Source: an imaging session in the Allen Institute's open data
# Motionless stripes set the visual cortex of a still mouse beating at 3.7 Hz

For an hour this mouse faced a screen of stripes that did not move, except to turn through a right angle every ten seconds or so. Its primary visual cortex did not settle into a steady response. Whenever the animal sat still, thousands of neurons slipped in and out of a shared beat of just under four cycles a second. The beat filled almost half of the still time, vanished during running, and all but disappeared when the stripes gave way to grey.

Beneath the beat, the cortex held a very literal picture. Cells told apart gratings of the same orientation, probably by where the bars lay, and kept doing so for as long as the stripes stayed. Each grating then left a faint negative of itself behind. During the beat this standing picture was about a third weaker, yet the response to a change, the one event that could earn the mouse water, was largely spared.

## The circuit and the experiment

Primary visual cortex (V1) receives the retinal image through the thalamus. Thalamic input arrives mainly in layer 4 and passes up to layers 2 and 3, which send it on to other cortical areas. From other work we know that this pathway changes its behaviour from second to second as an animal moves, rests or becomes aroused.

The mouse was a male, 202 days old. Its excitatory and inhibitory neurons alike carried the fast calcium indicator jGCaMP8s, tethered to ribosomes so that the signal comes from cell bodies and little from the surrounding fibres (Grødem and colleagues, Nature Communications, 2023). The two classes cannot be told apart here, though most cells will be excitatory. A two-photon microscope followed 3,917 cells, 9.5 times a second, in seven planes from 52 to 281 µm deep. These run from about the base of layer 1 through layers 2 and 3, perhaps reaching layer 4. "Deep cells" below are those at 201 to 281 µm. Activity is given as the fractional change in fluorescence, ΔF/F.

The task was an early stage of training in change detection. The screen showed 340 static gratings in succession, without gaps, for a median of 8.8 s each. Licking within about a second of a change earned water. There were four gratings, at 0°, 90°, 180° and 270°, and every change swapped the orientation. The 0° and 180° gratings have the same orientation, as do 90° and 270°; I call these pairs twins. Five minutes of grey came before and after the task, and a repeated film ended the session.

The mouse already knew something of the rule. In the first 25 minutes it licked within a second of about 60% of changes, where its habit of licking every few seconds predicts 16%. Then it quit, answering only 4 of the remaining 199 changes that came without free water. Everything measured below comes from this one session in one animal, without pupil size or gaze.

## A rhythm that comes with stripes and stillness

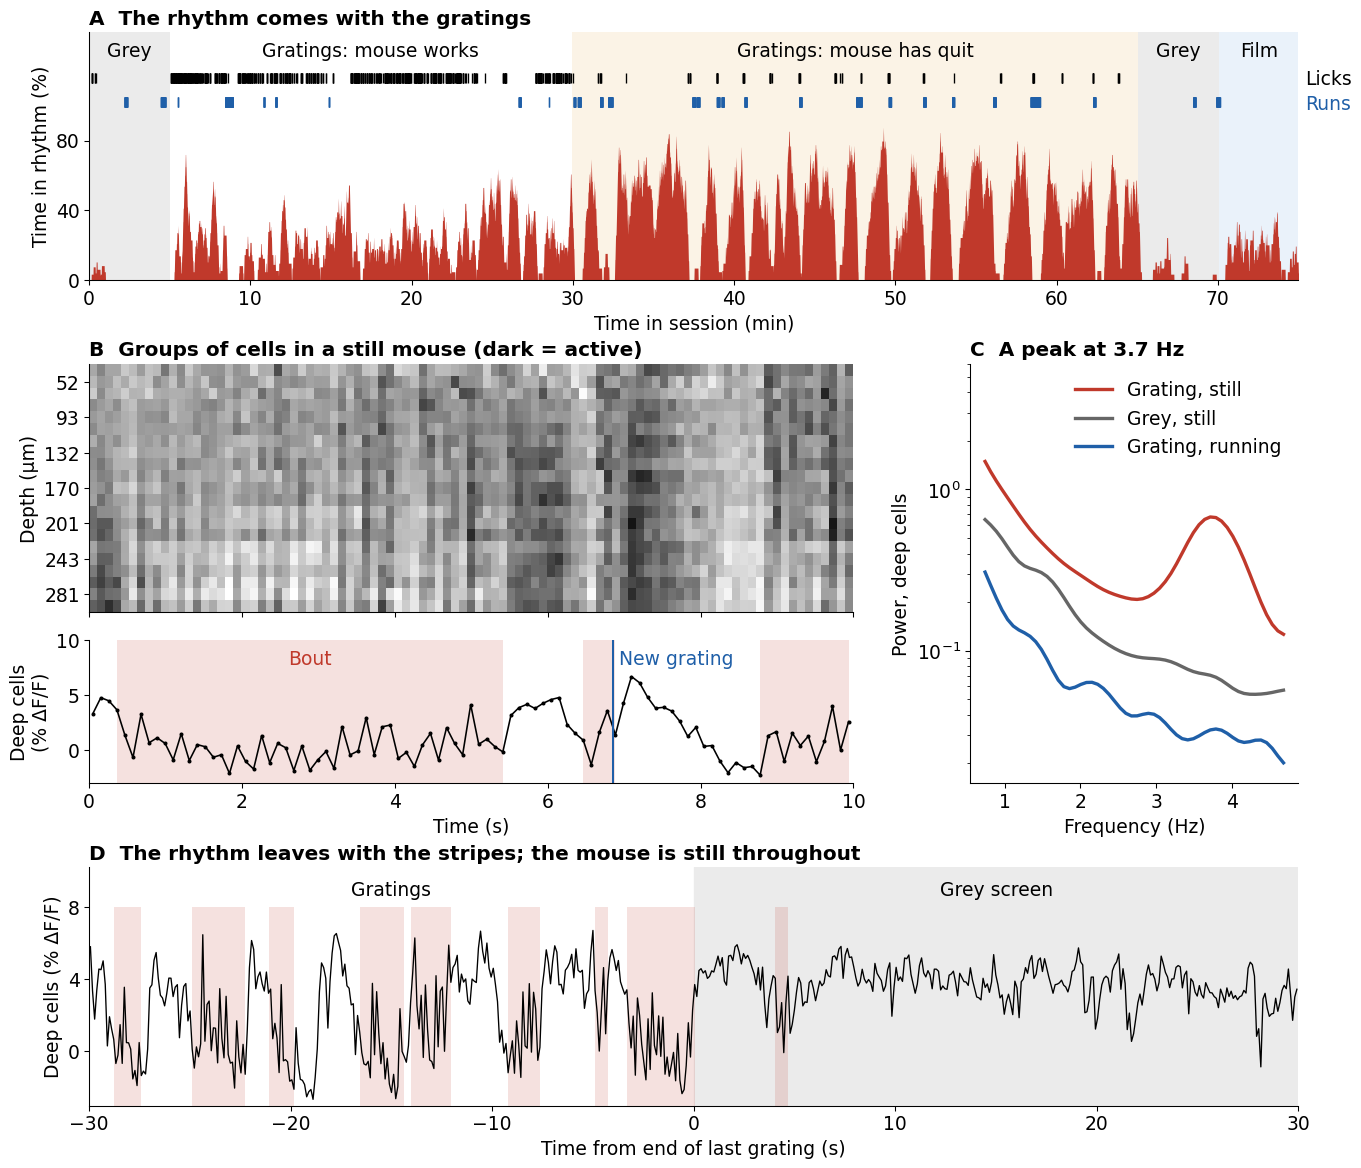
**Most of the population joins a 3.7 Hz beat.** The deep cells alternated between two modes: a high, fairly smooth level of activity, and a lower level broken by regular pulses. There were 715 bouts of pulsing in the hour, lasting a median of 1.3 s and at most 6.9 s. A bout here is half a second or more in which activity at 3 to 4.5 Hz exceeded a level reached only 2.5% of the time on grey.

With a grating on the screen and the mouse neither licking nor moving the wheel, bouts filled 46% of the time. In the equally still mouse facing grey they filled 3%, as the definition dictates, but power near the peak frequency was also eight times lower. In 128 s of running in front of gratings there were no bouts at all. The end of the task made the point sharply. The mouse stayed still throughout, and bouts fell from 48% of the last minute of gratings to 2% of the first minute of grey. The film gave an intermediate 17%, without a clear peak in frequency.

The beat reached 97% of cells more strongly than chance allows, and they rose and fell together. It was largest in the deep cells, although these also gave brighter signals. It is unlikely to be an artefact. Movement of the tissue should brighten some cells and dim others, and should worsen with running. Stray light from neighbours does not explain it either, since the beat was about twice as large in cell bodies as around them, and 73% of cells kept it with all surrounding light removed. The small delays between cells scanned early and late in each image fit a true 3.7 Hz rhythm, and do not fit the faster one that could masquerade as it at this imaging rate.

Electrical recordings have found a 3 to 5 Hz rhythm in mouse V1 that visual stimuli can evoke (Einstein and colleagues, Journal of Neuroscience, 2017). It has been tied to the loop between thalamus and cortex and likened to the human alpha rhythm (Nestvogel and McCormick, Neuron, 2022), although its origin is disputed. Familiar stimuli promote a similar oscillation near 5 Hz (Gao, Lim and Chubykin, Journal of Neuroscience, 2021). This is probably the same family of rhythm. What stands out here is that it needed no fresh stimulus: it still filled 37% of still time more than 12 s into an unchanging grating. My guess is that steady visual drive recruits enough delayed inhibition to make the loop ring. Low arousal may help, although Einstein and colleagues found their rhythm about equally often at high and low arousal.

## What breaks the rhythm, and what the rhythm costs

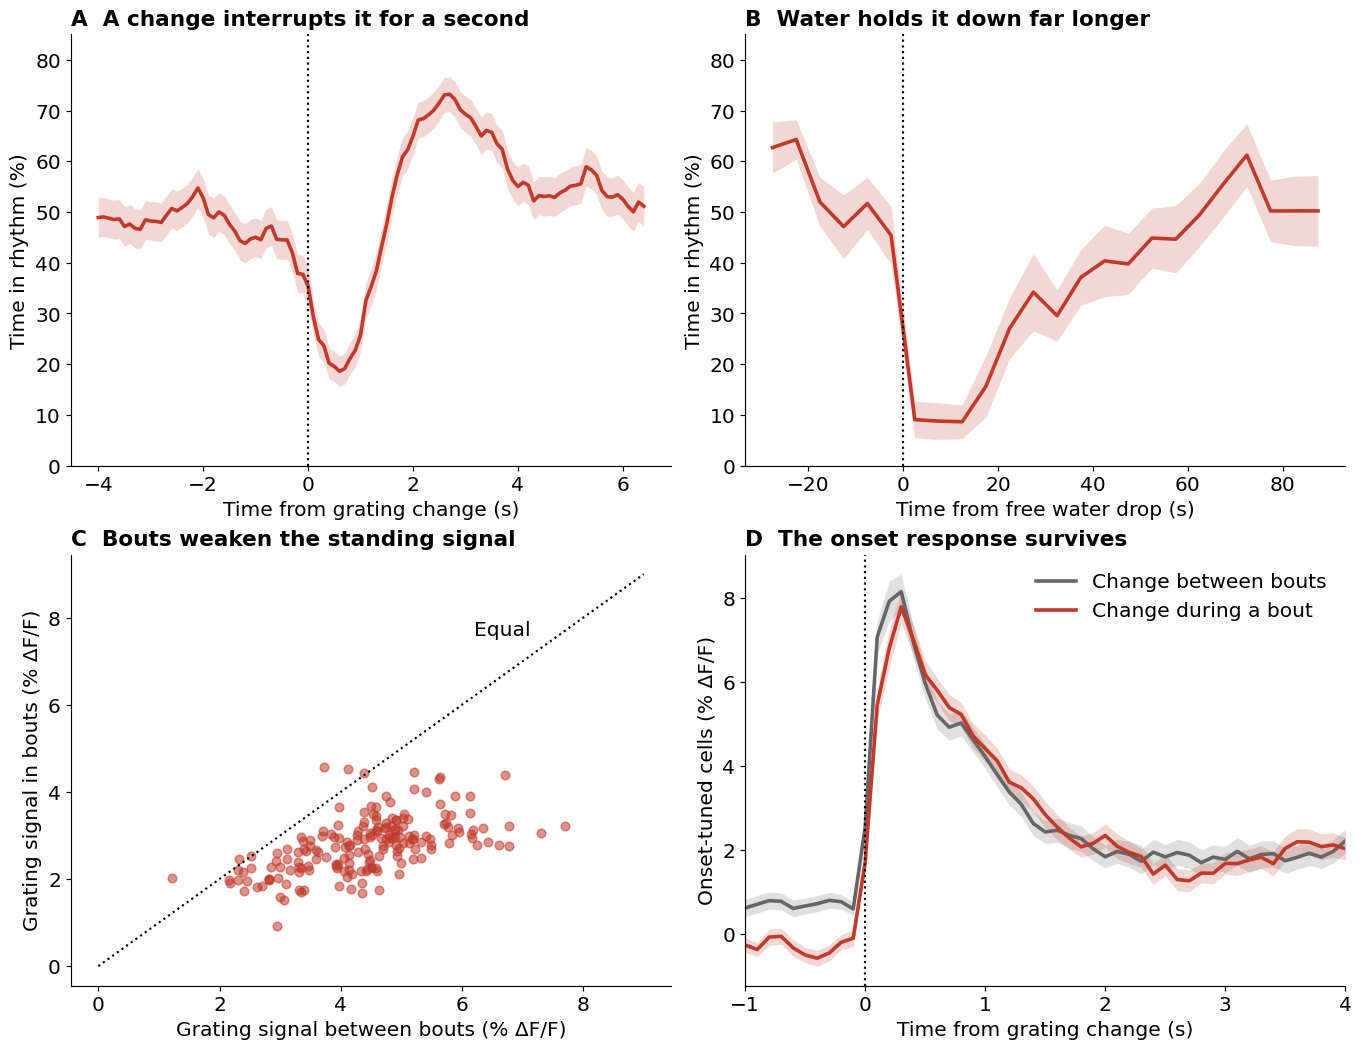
**A new grating breaks the beat for a second; after water it stays down for tens of seconds.** Across 163 changes around which the mouse stayed still, time in bouts fell from 49% beforehand to 21% in the first second. It then overshot to 69% between 2 and 3.5 s. A new image therefore first interrupts the rhythm and then encourages it, without any help from licking or running.

After the mouse quit, every tenth miss in a row brought a free drop of water with the next change, roughly every 100 s. The mouse usually drank and often ran briefly. The rhythm fell after all 17 drops, from 54% of the time to about 10% over the next 20 s, and full recovery took about a minute. Even in the still moments 10 to 20 s after a drop, bouts filled only 21% of the time. Two long runs without water left a similar lull, so being roused probably mattered more than the water itself.

The two time scales suggest two mechanisms. A volley of visual input could knock the circuit out of its cycle directly, while a slowly fading arousal signal, perhaps acetylcholine or noradrenaline, could keep it out. Neither was measured. The rhythm is also no simple marker of having given up. It filled 22% of the working period and 39% of the time after quitting, but the working mouse fidgeted far more. In still moments alone the gap narrowed to 39% against 47%.

**During bouts the standing picture weakens, but the news of a change is largely spared.** The standing signal is the extra activity of cells that prefer the current grating over cells that prefer the other orientation, from two seconds after a change onwards. During bouts it was 37% smaller than between bouts of the same presentation (95% interval, 35 to 39%). It fell in 97% of the 187 presentations that contained both modes. The loss grew modestly with depth, from 27% in the upper planes to 39% in the bottom one. Running had the opposite effect, raising the signal to about 1.5 times its level between bouts.

Enough signal remained to identify the stimulus. A single snapshot of the population, a tenth of a second's worth, named the right one of the four gratings 98.8% of the time during bouts and 99.7% between them, on trials not used to learn the patterns.

The response to a change was sturdier still. Population activity peaked about 0.3 s after each change and was back to its earlier level by 1.2 s. When the change landed in a bout, the early response of cells tuned to the new grating reached 93% of its usual level (interval, 81 to 106%). The working mouse caught 18 of 32 changes that arrived during a bout and 49 of 83 that did not, or 56% against 59%, though so few trials could hide a drop of 20 points. Einstein and colleagues found that the rhythm reduces visual responsiveness. Here that holds for the sustained response, but V1's response to a large, abrupt change lost little. A fainter change might fare worse.

Quitting did not dim the early response either: it stayed at 97% of its size in the working period. One result points the other way, since caught changes drew an 18% larger response than missed ones while the mouse worked (interval, 2 to 35%). Movement could account for that. On the whole, V1 went on announcing changes that the mouse no longer acted on, so the decision to stop was probably made elsewhere.

## Two orientations, four groups of cells

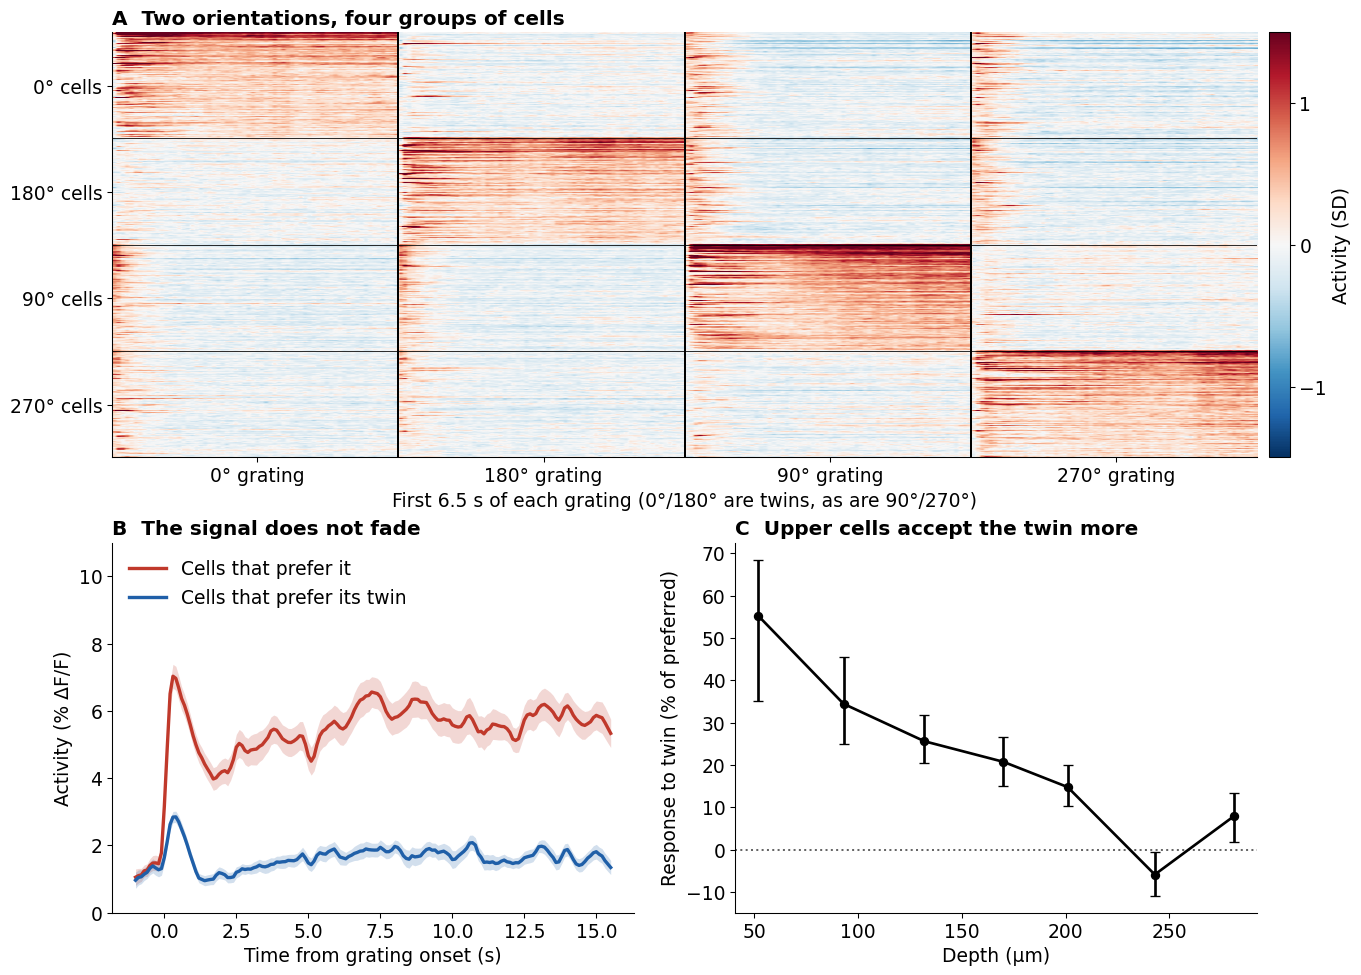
**Cells distinguish twin gratings, most sharply at depth.** Between 2 and 4 s into a grating, 57% of cells responded unequally to the four gratings, against 0.1% with the labels shuffled. The share was 45% in the upper planes and 71% among deep cells. Of all cells, 38% told a grating from its twin. Many preferences were slight: grating identity explained more than a quarter of the trial-to-trial variance in only 9% of cells.

Sorting the selective cells by their favourite gives four groups of 454 to 697 cells. The figure shows the 150 most selective of each. On separate trials, a cell's response to the twin of its favourite was on average only 12% of its response to the favourite, taking the other orientation as zero. Across the population, twins lay 89% as far apart as gratings at right angles.

Turning a grating through 180° keeps its orientation but can exchange the positions of its light and dark bars. I could not inspect the images, but this is the natural explanation. Classical "simple" cells have separate subregions for light and dark, and respond only when the bars fall in the right place. "Complex" cells are thought to pool such inputs and so tolerate shifts. The depth profile of the sustained response fits that scheme. The twin evoked 6% of the preferred response in deep cells and 29% in the upper planes, rising to 55% in the sparse top plane, where many cells are probably inhibitory neurons of layer 1. Signals were weaker near the surface, but the gradient survives a measure that does not depend on picking each cell's favourite. Differences between twins made up 62% of the reliable stimulus-related variance at depth and 49% above. At a grating's onset the gap was much smaller.

After their first burst, these groups did not fade. In the 45 gratings that lasted over 16 s, the standing signal was 4.0% ΔF/F at 2 to 4 s and 4.4% at 14 to 16 s. Cells picked out by their onset responses behaved differently, falling to about a third of their peak within a few seconds. Nor were cells indifferent to the gratings simply blind: 65% of them responded reliably to the film, as did 76% of all cells.

## Each grating leaves its negative

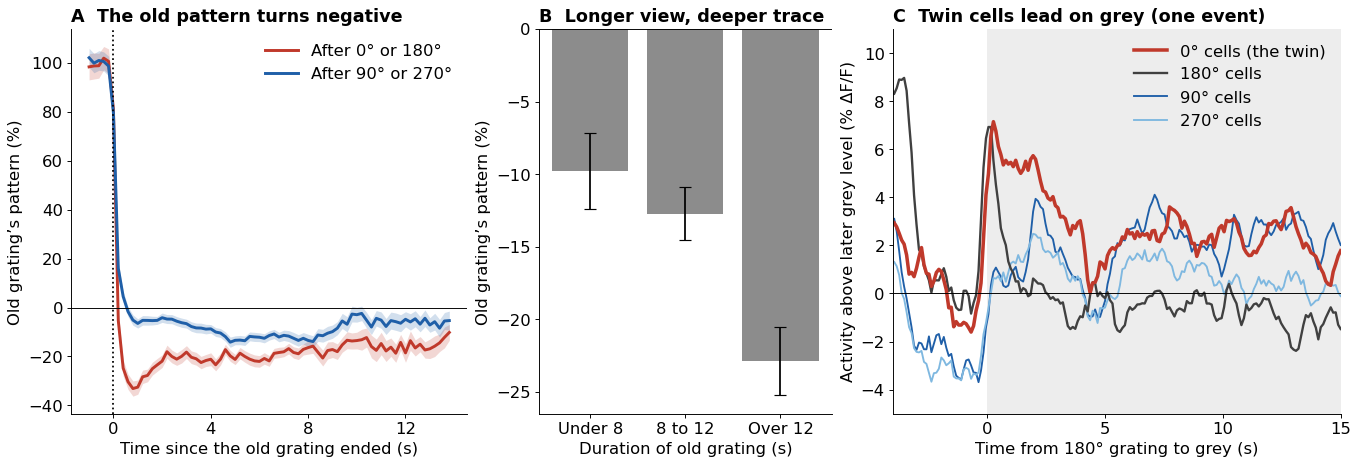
**The previous grating persists, with its sign reversed, for ten seconds or more.** Each grating could follow either of two twins, so the same image was seen with two different pasts. The pattern of activity that distinguished the old grating from its twin collapsed within about half a second of a change and then turned negative. Cells that had preferred the old grating were now relatively quiet, and cells that preferred its twin relatively active.

From 0.5 to 4 s after the change, this reversed pattern had 15% of the strength of the original. It still had 9% at 10 to 14 s. Six seconds into a new grating, the population revealed which twin had come before on 72% of trials, where chance is 50%. Lingering calcium cannot be the cause, because it would preserve the old pattern with its original sign.

Longer viewing left a deeper trace: 10% after gratings shorter than 8 s, and 22% after those longer than 12 s. This dependence was clear while the mouse worked and weaker afterwards. The two orientations also differed, with 24% after 0° or 180° and only 6% after 90° or 270°, narrowing to 20% against 12% at 4 to 8 s. I have no explanation for that asymmetry.

Tired cortical cells could produce such a reversal, but one event hints at something more. When the last grating, at 180°, gave way to grey, a bout ended and every group rose. For two seconds, cells preferring 0° were nearly as active as they normally were to their own grating. Measured from their later level on grey, the groups for the other orientation reached only about a quarter as high, although the 90° group caught up within five seconds. A negative afterimage would look like this. Patches of retina that had adapted to dark bars would report grey as bright, and the reverse, drawing the twin on a blank screen. A retinal source is my guess, and whether the mouse saw anything is unknown.

## What stays fixed and what is shared

**Preferences hold through the hour, with a slow drift.** Of 1,333 cells that were selective in the first third of the trials, 76% had the same favourite grating in the last third, and 89% the same orientation. Measurement noise explains only part of the turnover, since equally large sets of trials mixed in time agreed for 88% of cells. Sharply selective cells were steadier, with 92% keeping their favourite. The similarity of population tuning declined gradually, from a correlation of 0.79 between neighbouring sixths of the task to 0.64 between the first and the last.

This need not mean that synapses changed. Cells that depend on exactly where the bars fall will change their responses if the eye shifts slightly. During running, every mistaken reading of the population named the correct grating's twin. Most came from one run in which the 270° group became active under a 90° grating, as a shift of gaze would predict. Slow movement of the tissue and the change in the mouse's state may also contribute.

**Cells share one broad fluctuation, with weaker ties inside each group.** With the average response to each grating set aside, the largest shared fluctuation carried 7% of the variance on a half-second scale and moved 98% of cells in the same direction (4% and 82% with all surrounding light removed). It fell with the rhythm (correlation −0.56) and rose with movement (0.52).

Among strongly selective cells in different planes, two members of one group had a correlation of 0.16 while their grating was on. Their correlation with members of other groups was 0.07 to 0.08. Most of this reflected the common state. With rhythm, movement and overall activity accounted for, 0.025 remained within a group, and −0.013 between twin groups. That slight opposition could come from mutual inhibition or from small eye movements that favour one twin at the other's expense.

The groups were faintly visible even on the grey screen before the first grating appeared. Members correlated at 0.027, against about 0.022 for other pairs, a small excess that none of 200 shuffles matched. They probably share inputs or connections that exist without the stimulus. From moment to moment, however, what these neurons had most in common was the state of the whole circuit: beating in a still mouse, or firing steadily in one that had just been roused.

